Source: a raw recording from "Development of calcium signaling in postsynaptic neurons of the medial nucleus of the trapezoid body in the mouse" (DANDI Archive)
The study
The MNTB is an auditory brainstem relay of glycinergic neurons, each driven by a giant glutamatergic synapse, the calyx of Held. The authors imaged calcium in MNTB neurons in slices from mice aged one day to three weeks, spanning hearing onset (about day 12), while giving transmitter receptor agonists or trains of electrical stimuli.

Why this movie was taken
It is one of many recordings made to compare receptor-mediated calcium signalling across ages. Here AMPA, an agonist of AMPA-type glutamate receptors, was applied to a slice from a female mouse at postnatal day 21. Application time and dose are not stored. Widefield GCaMP fluorescence (brighter when calcium rises). Left: fluorescence at fixed contrast, not bleach-corrected. Right: dF/F against each pixel's first 40 s, roughly bleach-corrected by region, 1.5 px smoothing, background not subtracted; black -6.5%, dark grey no change, white +19.5%. In it, paired light and dark edges suggest movement, slowly darkening cells may be bleaching, and bands or uniform shifts may be optical. 100 frames, about 6 s apart, 0 to 594.9 s; every second raw frame, pixels binned 4x4. No motion correction; scale not recorded; view may be rotated or mirrored. The recording was not selected for its content and may be uneventful.

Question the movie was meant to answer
Does fluorescence in MNTB cells change during the AMPA recording at this age, and if so when, where and in which direction?

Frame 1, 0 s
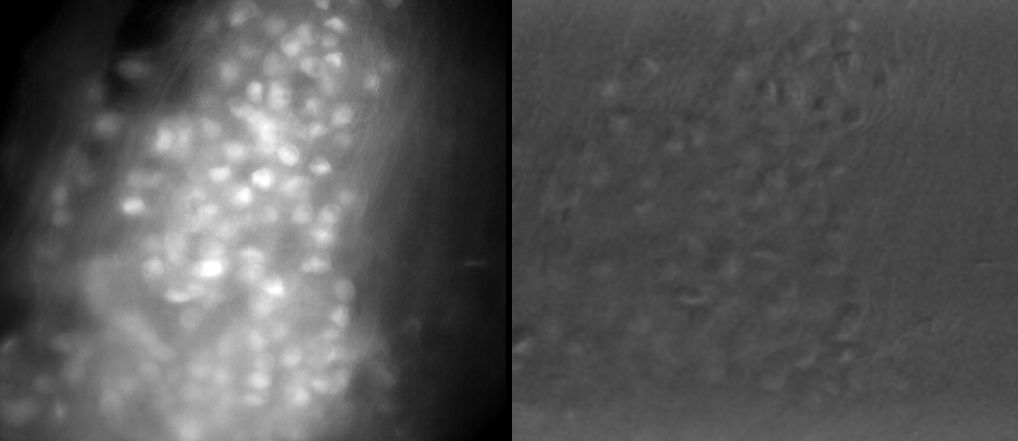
The MNTB is at rest here: dozens of rounded cell bodies, most likely its principal neurons, are packed into an elongated nucleus and already glow with GCaMP. Brightness differs from cell to cell, but this mixes indicator expression, depth and resting calcium, so it does not rank their activity. The haze between them is probably neuropil and out-of-focus cells.

In the intact brainstem, globular bushy cells of the opposite cochlear nucleus drive each neuron through one calyx of Held. Glutamate opens fast AMPA receptors, the neuron fires, and it releases glycine onto other auditory nuclei with precise timing. Bath AMPA bypasses the calyx and depolarises the neurons directly. Calcium could then enter through voltage-gated channels and any AMPA receptors lacking GluA2, while pumps, exchangers and buffers oppose the rise. By day 21, over a week after hearing onset, work elsewhere shows strong potassium conductances that limit firing, so a mature cell might respond weakly or briefly.

No population response is visible yet. dF/F lies near zero, as it must within its own baseline window; a few somata sit slightly above it, perhaps from small resting fluctuations or early bleaching, and paired edges around others suggest slight tissue movement.

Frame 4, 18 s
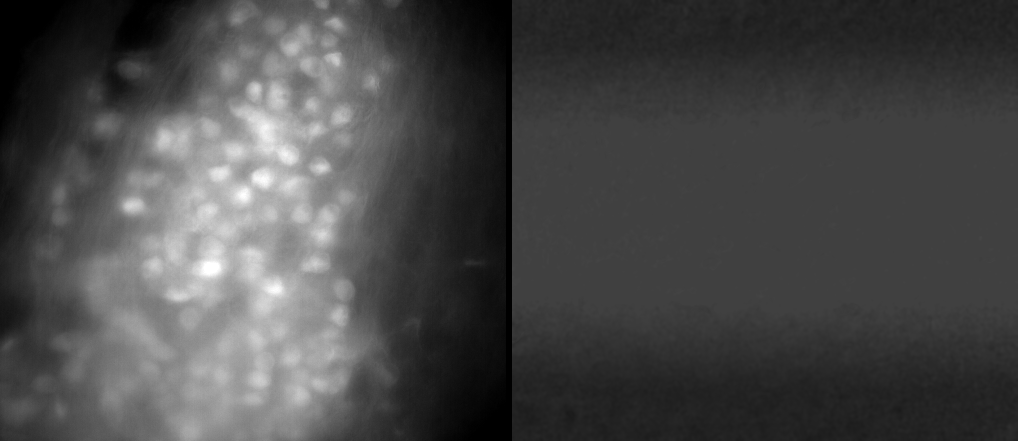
The MNTB neurons remain at rest, and no cell or cluster shows a calcium rise that could be read as an AMPA response. The same somata keep their relative GCaMP brightness throughout. The slight excess some of them had at the start fades by about 12 s, together with the paired edges, but this doesn't mean that the slice has settled: raw fluorescence shows the cells still creeping sideways and losing sharpness slightly from frame to frame. The excess fades because dF/F is drawn against a baseline averaged over this same stretch, perhaps with some early bleaching added; a small fall in resting calcium can't be excluded, but nothing points to it.

The dimming at two opposite ends of the field at 18 s is not a calcium drop: it runs straight across the nucleus and the cell-poor tissue beside it alike, so it is probably optical. The very flat middle isn't proof of silence either, since this frame lies inside the baseline window and may nearly equal the baseline itself. Either AMPA has not yet reached the cells, or any early effect is too small to see.

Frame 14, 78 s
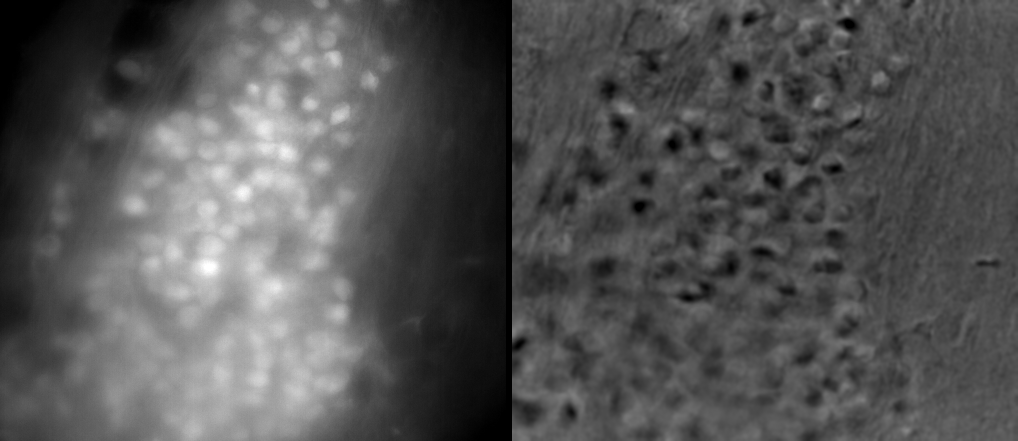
The MNTB neurons still show no coordinated calcium rise. Instead the tissue is probably shifting, mainly in depth. In dF/F many somata fall below baseline from about 30-36 s, while a few at the nucleus edge and between the dark ones brighten, but the underlying creep is older: raw GCaMP fluorescence has been losing cell outlines steadily since the first frames. By 78 s the gaps between the cell bodies fill with haze, and even a small streak in the cell-poor tissue dims. That pattern fits bright cells leaving focus as others enter it, with crescent-shaped edges adding some sideways movement. The nucleus as a whole loses only about 2% of its fluorescence, less than many single somata, as expected if light is spread rather than lost. A fall in calcium alone would not blur the tissue, although a small one, or bleaching, could be hidden here.

Solution exchange or slice relaxation could cause this. If AMPA has arrived, sodium and chloride entry followed by water could swell the neurons and move the tissue, but that is a guess. By 78 s the slight lift reaches cell-poor tissue too, so it isn't specific to neurons.

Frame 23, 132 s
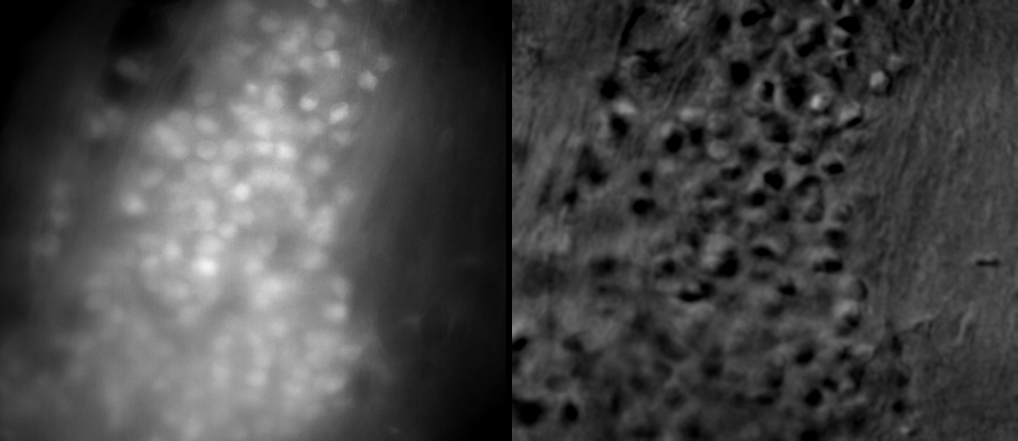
The MNTB neurons still show no calcium rise that spreads through the population. The displacement that began earlier continues in the same direction: the somata already below baseline at 78 s deepen gradually, mostly without new cells joining, while a few neighbours at the nucleus edge and a patch near its centre stay bright or gain slightly. Fine light-dark streaks also sharpen in the fibre-rich tissue beside the nucleus, where there are few cell bodies to respond, so the tissue as a whole is probably still creeping through focus.

Bleaching or calcium extrusion may add to the dimming, but neither alone explains the fixed mix of darker and brighter cells. The extra darkening at 132 s reaches the cell-poor tissue too, particularly toward the ends of the field, so it is probably optical, like that at 18 s.

AMPA may not have arrived, or these mature neurons may limit its calcium effect; slow swelling remains possible but untested. A small rise could be hidden.

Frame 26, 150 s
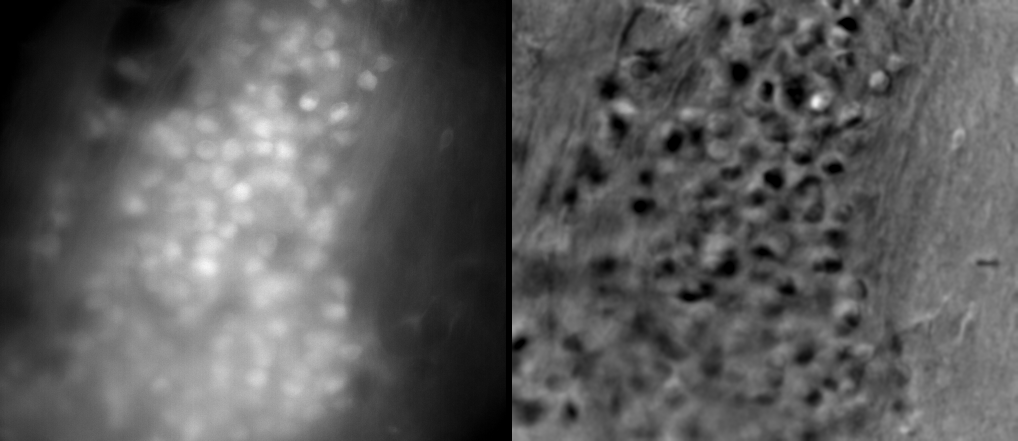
The first cells now probably begin a calcium rise. One MNTB soma just inside the outer edge of the nucleus, beside a persistently dark neighbour, brightens in raw GCaMP fluorescence by about 8% between 132 and 144 s, while the nucleus as a whole is not rising. An isolated cell in the neighbouring fibre-rich tissue does the same: it had been drifting slowly into focus as a small ring, but from 138 to 150 s its excess over the surrounding tissue climbs by roughly three quarters. Its dim centre suits GCaMP excluded from a cell nucleus. By 150 s several rounded somata in the middle of the MNTB lift too. The dark somata keep their places, and the slice has almost stopped shifting, so refocusing explains this poorly. Calcium entry after AMPA-driven depolarisation could do it, since cells differ in receptor number, depth and drug access.

The broad lift is different: it appears first and most strongly in dF/F on the cell-poor side, without cell outlines. Added light would raise dF/F most where GCaMP is dim, so this is probably optical, perhaps tied to solution exchange; a recording from the same mouse with another agonist shows a similar lift at about this time. Calcium in fibres or glia is possible too.

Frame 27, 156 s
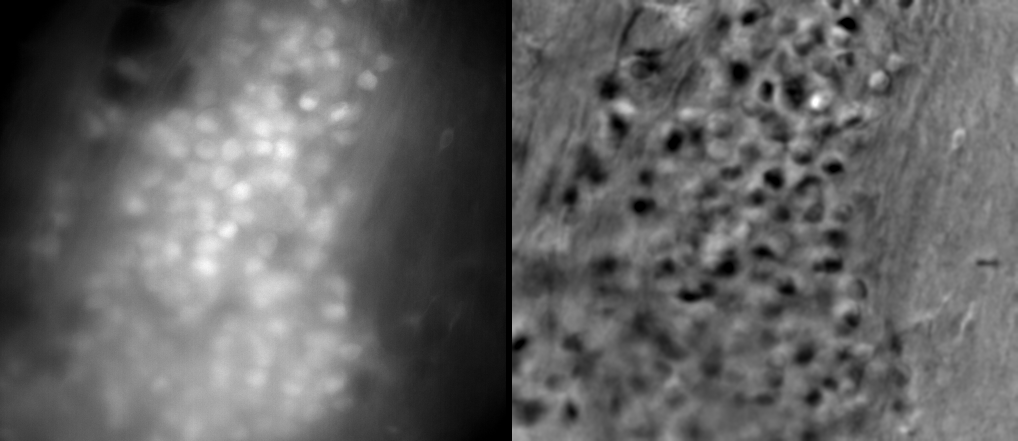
The MNTB neurons now begin a shared calcium rise. Between 150 and 156 s somata throughout the better-focused two-thirds of the nucleus brighten together in raw GCaMP fluorescence, typically reaching about 6% above their level near 141 s, and one central soma jumps by about 10% in a single frame. The cell-poor fibre tissue hardly changes over the same 6 s, so the rise within the nucleus isn't just the broad brightening described at 150 s. The dark somata keep their places and shapes. A focus shift could brighten some cells at the expense of others, but would not readily lift the whole region.

AMPA reaching the slice is the likeliest cause, since so many neurons start within two frames: the receptors depolarise the cells, and maturing MNTB neurons carry L-, P/Q-, N- and R-type calcium channels that could then admit calcium (PMC3289649). Spontaneous firing would hardly recruit so many at once. The haze between somata lifts with them, from neuropil, deeper cells or scattered light. The isolated cell in the fibre tissue keeps gaining over its surroundings. The blurrier end of the nucleus rises little more than the broad lift does.

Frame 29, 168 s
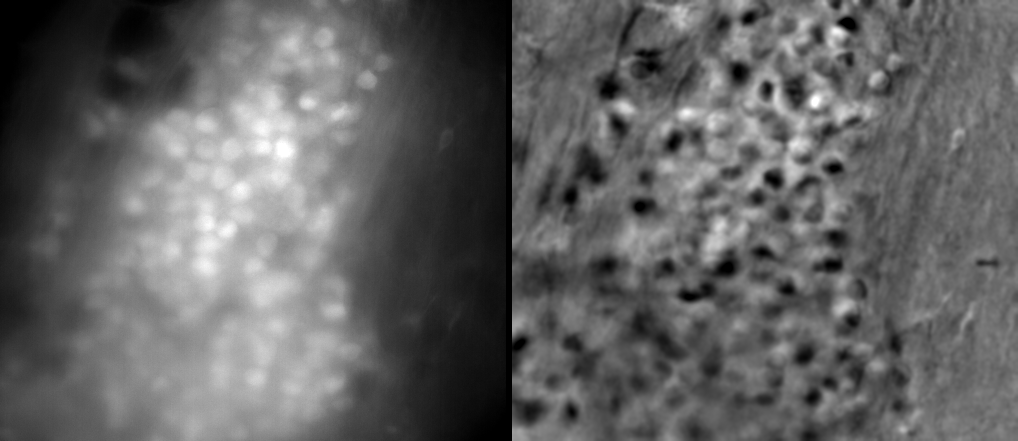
The calcium rise in the MNTB strengthens and now involves most neurons in the better-focused two-thirds of the nucleus. By 168 s somata in its middle stand about 9-11% above their level near 141 s, and many show as whole rounded cells. The fibre tissue meanwhile loses much of its brief lift, and the sharpness of the nucleus stays constant, so neither added light nor a focus step explains the rise. Even the dark somata, which mark where cells were in focus at baseline, stay in place and are lifted with the region.

The neurons share the onset but not the course. Most keep climbing, while a few, including the central soma that jumped at 156 s, peak at about 162 s and already slip back by 168 s. Those cells may fire only briefly, or their pumps and exchangers may clear calcium faster. A slow build-up over several frames would suit AMPA accumulating in the bath, with calcium entering through voltage-gated channels and perhaps some receptors lacking GluA2. The blurrier end changes no more than the fibre tissue; drug may reach it later, its cells may respond less, or blur may hide them.

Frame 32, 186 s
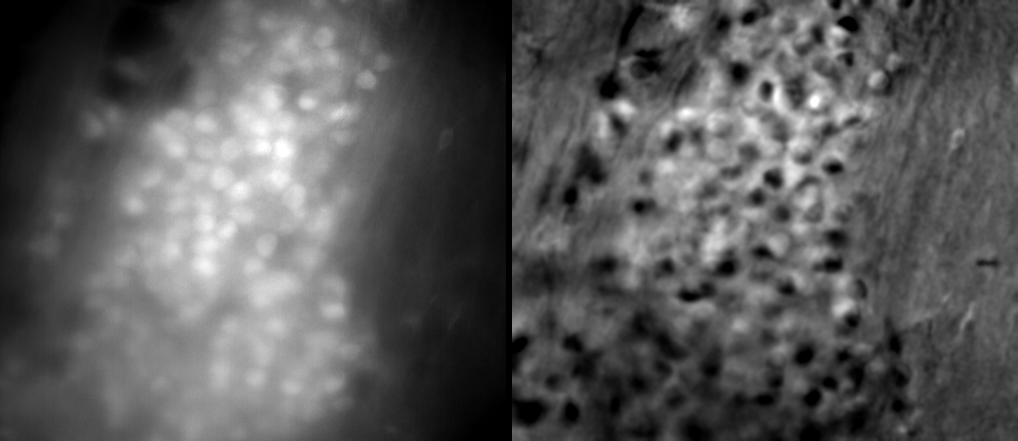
The calcium response of the MNTB reaches its maximum and levels off. Mean fluorescence in the middle of the nucleus peaks near 180 s, about 10% above its level at 138-144 s, and is almost as high at 186 s; roughly 60 of about 100 measurable somata have gained more than 5%, and the strongest 15-19%. The fibre tissue has by now fallen back to its earlier level, so this is a change in the nucleus and not in the light. Sharpness stays constant, and dark neighbours keep their places, which favours calcium over refocusing.

Within the plateau single cells still differ. Two rounded somata on the side toward the cell-poor tissue keep brightening through 174, 180 and 186 s, while others that were bright at 162-168 s decline. That fits AMPA holding many neurons depolarised while calcium entry and extrusion balance differently in each. The haze lifts too, from neuropil, deeper somata or scattered light.

The stronger darkening toward both ends at 186 s also crosses cell-poor tissue, so it repeats the optical dimming of 18 and 132 s. It could hide a small rise at the blurrier end, so that end's apparent silence can't be interpreted.

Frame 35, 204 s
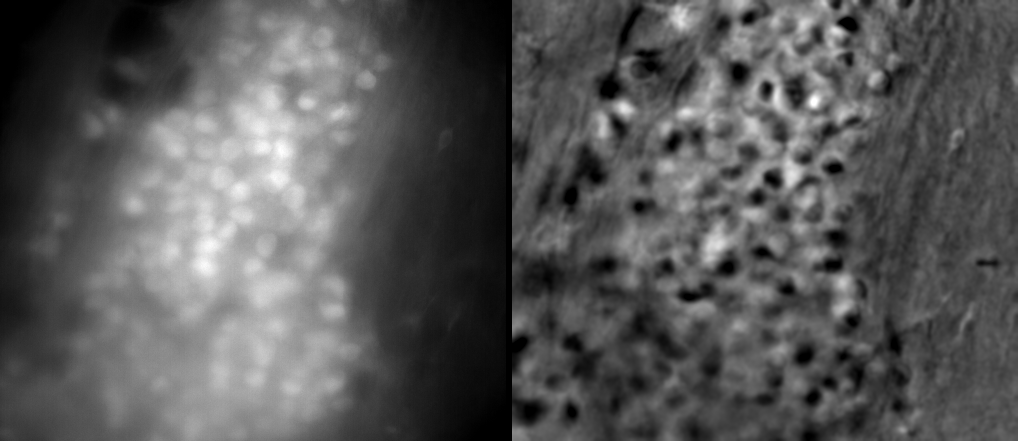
The MNTB neurons are now recovering from their calcium rise. Fluorescence falls across the middle of the nucleus from 192 s onward, and by 204 s about a third of the gain has gone, in rounded somata and in the haze between them. The nucleus keeps its sharpness and dark neighbours keep their outlines, so refocusing is an unlikely cause. The fibre tissue fades as well, but by only about 1.5% against nearly 3% in the nucleus, so most of the fall is local. Pumps and exchangers now outpace calcium entry, either because AMPA is washing out or because receptors desensitise and channels inactivate; the frames can't separate these.

The decline takes tens of seconds, much slower than GCaMP would need to report the end of a single burst of firing, which suits a slowly changing drive shared by many cells. A few bright dF/F spots barely change and may be displaced cells. The blurrier end recovers broadly, without cell outlines, consistent with its darkening at 186 s having been optical; one or two somata there may just be starting to brighten.

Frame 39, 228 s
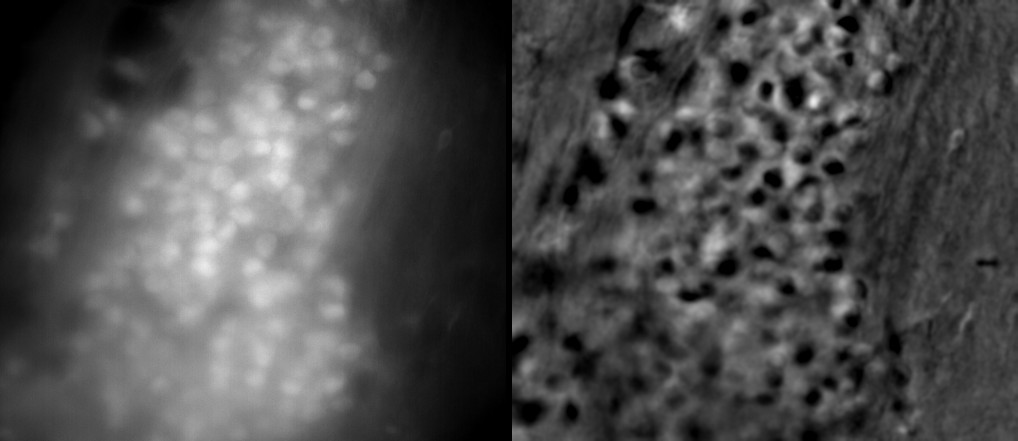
Most MNTB neurons have nearly finished recovering, while a few in the blurrier half respond late. In the better-focused part of the nucleus, fluorescence by 228 s is back to within about 2-3% of its level before the rise, as expected once pumps and exchangers clear calcium and entry has waned. Part of the fall is shared with the cell-poor tissue and is probably bleaching or optical, so it shouldn't all be counted as clearance.

At the blurrier end, about half a dozen rounded somata go the other way: they brighten from about 204 to 222 s, some by 2-3% of their fluorescence, in places where the same cells hardly rose at 156-186 s. They appear as separate whole cells and not as crescents, so delayed calcium entry is likelier than movement, although the tissue is again losing a little sharpness. Later drug access to that end, or to deeper cells, would explain the delay; neurons that need a larger or longer depolarisation are another possibility.

One dark soma on the flank of the nucleus darkens and broadens stepwise, and another beside the brightest dF/F spot deepens by the last frame; defocus, bleaching or falling calcium could each contribute.

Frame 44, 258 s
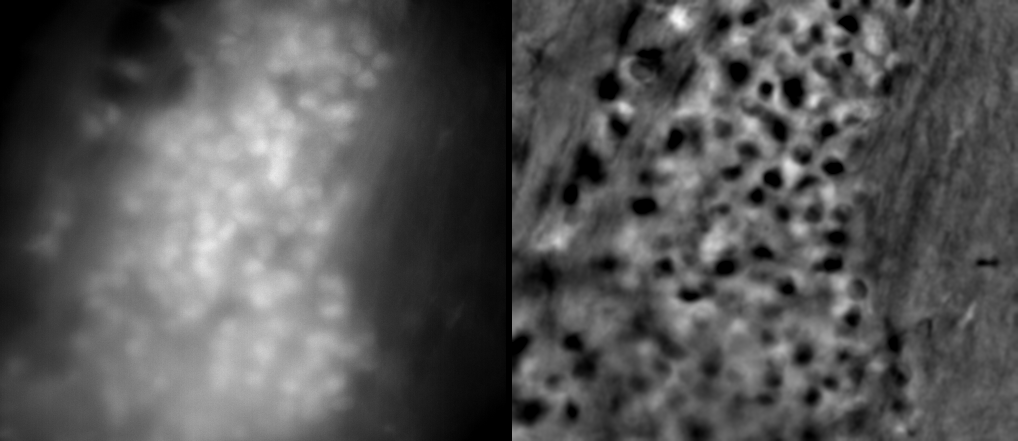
The main MNTB calcium response is over, and the tissue now loses focus faster than before. From about 240 s individual somata that were rounded and distinct in raw GCaMP fluorescence merge into haze, and the sharpness of the nucleus drops by about 15% between 240 and 258 s. Dark somata deepen while the gaps between them brighten, the pattern expected when cells leave the focal plane. The outer-edge soma, which had already fallen below baseline by 222 s, darkens only a little more. The isolated cell in the fibre tissue blurs and pales but doesn't disappear.

A slight lift accompanies the shift, about 2% in the nucleus and 1% in the fibre tissue from 240 to 258 s. It has no cell outlines, so I wouldn't call it a second response. Several somata of the blurrier half that brightened late are fading again, which would suit calcium clearance after a brief entry, though defocus adds to it.

The blurrier end darkens at 234 s and recovers broadly, so that is probably optical. The focus shift comes after the nucleus had recovered, so it can't account for the earlier rise. Solution exchange at washout or slow cell swelling could move the slice; neither is tested here.

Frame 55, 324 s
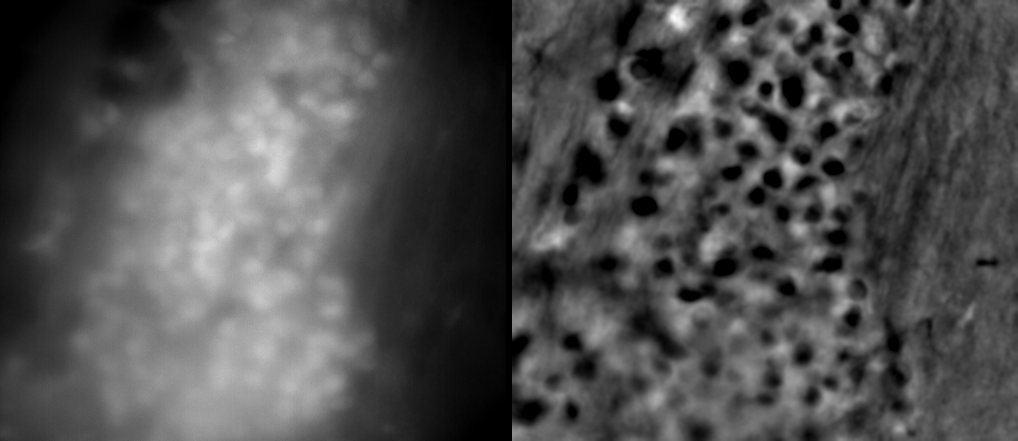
Most MNTB neurons stay at their recovered level, and the quick focus shift gives way to a slower loss of sharpness. Two cells of the blurrier half may still respond on their own: one soma near the fibre tissue gains about 3% between 264 and 276 s, and another, isolated on the opposite flank, gains about 4% between 276 and 288 s. Both then decline over the following tens of seconds while their neighbours merely fade. Such brief, separate rises suit late calcium entry, spontaneous or lingering from AMPA, but the tissue is still drifting, so refocusing remains possible. No group rises together.

Several partly dark or ring-like somata fill in darker without moving, probably because they continue to lose focus, though bleaching or slowly falling calcium would look similar. The brightest dF/F patches hold nearly steady, as displaced structures would. An oblique band in the blurrier half deepens gradually; it is longer than one soma, so it may be a capillary or cell-poor gap coming into place, or neighbouring cells dimming together.

Raw GCaMP fluorescence fades across the nucleus while dF/F stays comparatively level, as expected if bleaching dominates. The regional correction could also remove a slow, shared calcium change.

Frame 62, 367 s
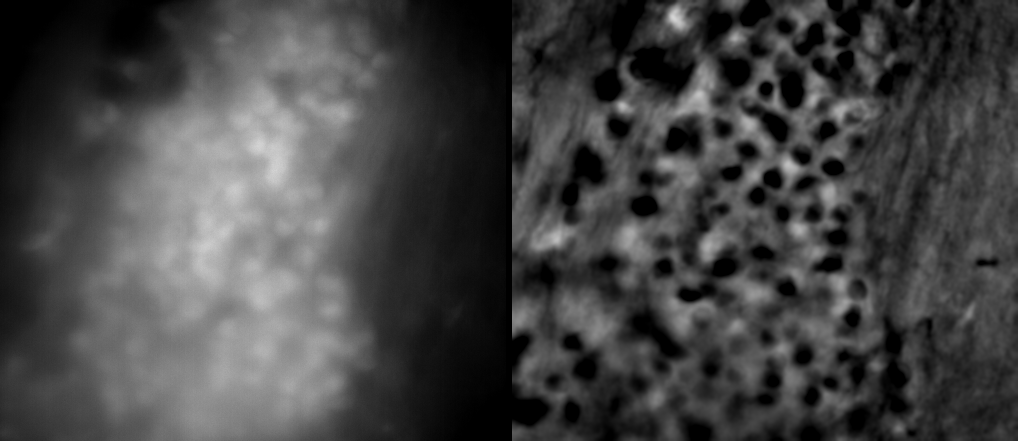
The MNTB neurons did not visibly start another calcium rise between 324 and 367 s: no soma brightens and stays bright, and no group of cells rises together. Dark somata and the bright patches beside them keep the same places, but the slice hasn't stopped moving: it creeps sideways at a rate not far below that at the start, and the nucleus loses about 8% of its remaining sharpness over this stretch. A shared rise as large as the one that peaked near 180 s would still stand out here; a weak rise in blurred cells, or a slow one shared across the nucleus, could be missed.

The tissue toward both ends darkens at 330 s, recovers by 337 s and darkens again from about 349 to 367 s, in neurons and cell-poor fibre tissue alike, so this is probably optical. The oblique band follows the same dips, so some of its earlier deepening may not have been local.

The quiet suits neurons that have recovered, with calcium entry no longer exceeding extrusion. AMPA may have washed out, or lingering drug may act only on desensitised receptors; the frames don't show which.

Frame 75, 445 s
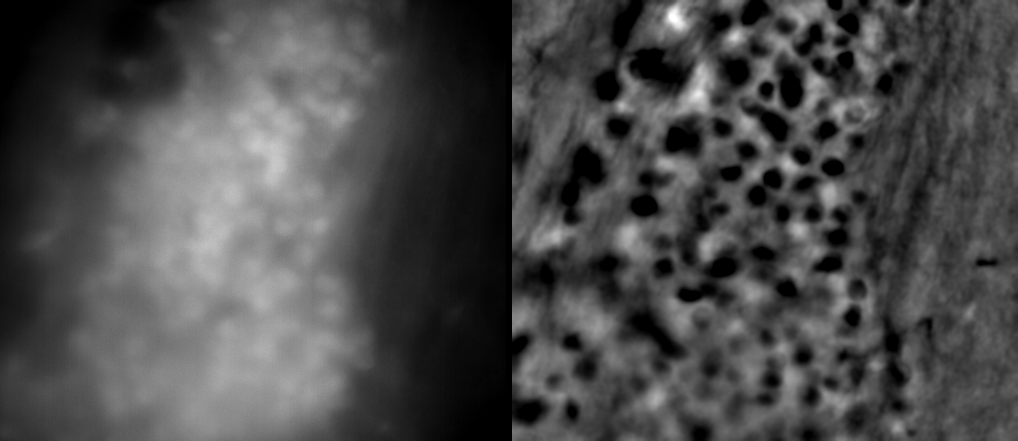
The MNTB neurons did not visibly change their calcium between 367 and 445 s: no soma rises and decays, and no group brightens together. Dark somata and the bright patches beside them keep their places. The darkening at both ends lifts in nucleus and fibre tissue by 373-379 s, returns for single frames at 385 and 439 s, and lifts again each time. Reversal within one 6 s frame, in cells and cell-poor tissue alike, supports an optical cause.

The oblique band stays dark between these dips and deepens slightly by 445 s, so at least part of it is a local structure, probably a capillary, a cell-poor gap or cells slipping out of focus. A ring-like profile at the nucleus edge, toward the fibre tissue, resolves gradually, stands out by 379 s and then holds for over a minute. Such a steady outline suits a displaced cell better than a transient, although a small sustained calcium elevation is possible.

The nucleus keeps losing sharpness slowly, but a response like that of 156-186 s, shared by many neurons, would still have shown. The neurons are therefore either free of drug again or no longer answering it.

